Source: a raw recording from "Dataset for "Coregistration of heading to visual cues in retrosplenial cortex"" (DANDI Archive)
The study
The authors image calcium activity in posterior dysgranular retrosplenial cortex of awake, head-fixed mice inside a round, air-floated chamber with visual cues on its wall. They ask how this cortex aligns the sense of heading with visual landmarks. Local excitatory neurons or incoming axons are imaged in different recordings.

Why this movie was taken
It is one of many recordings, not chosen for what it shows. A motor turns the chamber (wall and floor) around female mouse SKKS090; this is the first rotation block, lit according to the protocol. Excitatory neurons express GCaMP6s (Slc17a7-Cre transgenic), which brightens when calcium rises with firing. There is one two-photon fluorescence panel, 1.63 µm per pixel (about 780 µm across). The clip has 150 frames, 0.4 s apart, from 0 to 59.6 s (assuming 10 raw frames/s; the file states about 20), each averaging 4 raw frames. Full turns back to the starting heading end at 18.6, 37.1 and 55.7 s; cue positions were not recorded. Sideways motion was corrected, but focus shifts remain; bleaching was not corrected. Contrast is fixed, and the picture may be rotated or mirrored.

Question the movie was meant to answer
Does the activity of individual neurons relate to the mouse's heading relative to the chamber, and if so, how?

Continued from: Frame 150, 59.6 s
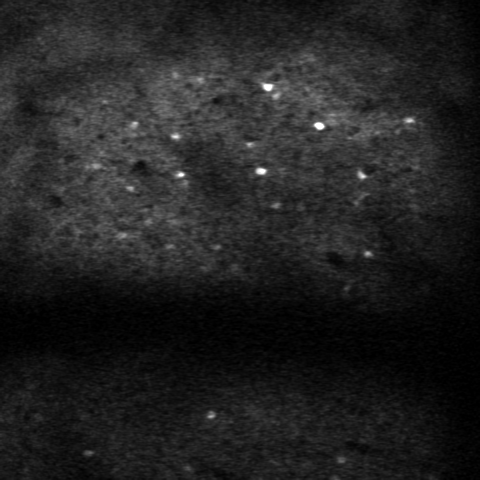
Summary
Excitatory neurons in posterior dysgranular retrosplenial cortex probably combine visual landmarks with head-direction input as the chamber turns around the fixed head. GCaMP6s turns their spiking into brightness that rises quickly and fades over a second or more. Over three turns, a sparse, changing set of somata, roughly 15 to 30 clearly lit at a time, brightens against the neuropil. During the first turn the fine grain of the neuropil moves away from its starting pattern and then largely settles, so slow axial drift probably explains part of the early turnover. The clearest probable firing onsets are a mid-tissue cell at 2.8 s, which halves within 2 s, an outer cell at 8.0 s, two cells at 37.6 s, and one mid-tissue cell that bursts twice, at 46.8 and 58.4 s. The neuron below the row's inner end is the strongest case: it rises at 23.2 s, stays bright to about 36 s and is faint by 39.6 s, while nearby cells change little. A few cells stay visible through nearly the whole clip, so high resting fluorescence could explain part of their signal. Abrupt changes across the tissue, such as those at 6.8, 11.2, 17.6 and 28.8 s, make many other changes ambiguous.

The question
For this clip the answer is mainly negative. At matched headings, brightness across the three turns correlates no better (mean 0.00 over 163 candidate spots) than when the turns are deliberately misaligned (0.005 ± 0.03), and no spot exceeds 0.4. The same comparison finds clear recurrence in another recording from this mouse (mean 0.16 against -0.02 ± 0.06), so it can detect turn-locked signals, although brain motion could contribute there. Turns two and three alone give a slight positive match (about 0.05 to 0.08, among the best of all alignments), too weak to assign to particular neurons. The strong neuron does not rebrighten between 41.8 and 46.4 s, and the twice-bursting neuron fires at headings more than 200 degrees apart. Heading alone therefore does not explain the visible activity. Axial drift, three turns and unknown cue visibility leave weak, broad or unreliable tuning possible.

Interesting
1. The active set follows elapsed time, not heading. Overlap between lit cells falls smoothly with the interval, from 46% at 8 s to 29% at one turn and 13% at two turns, with no rise at a full turn. Arousal, adaptation or slow axial drift could cause this; bleaching may add dimming but not new bright cells. I am fairly sure of the pattern, not the cause. A calcium-insensitive second label, pupil tracking and a stationary control would help separate these.

2. The strong neuron stays bright from 24.4 to about 36 s, more than half a turn, then does not repeat. This could reflect sustained firing tied to behaviour or internal state. I am fairly sure it is not mainly refocusing, because the surrounding neuropil keeps its grain, but unsure what drives it. Running and pupil records over many turns, or targeted electrical recording, could test this.

3. Two neurons about 270 µm apart switch on together at 37.6 to 38.0 s, just as the second turn is completed, while most others hold steady. Neither does so after the first or third turn. A shared input, such as a change in arousal or running, could recruit both; coincidence is also possible. My confidence in the joint onset is moderate to high, in its cause low. Longer recordings with running and pupil signals would show whether they are regularly co-active.

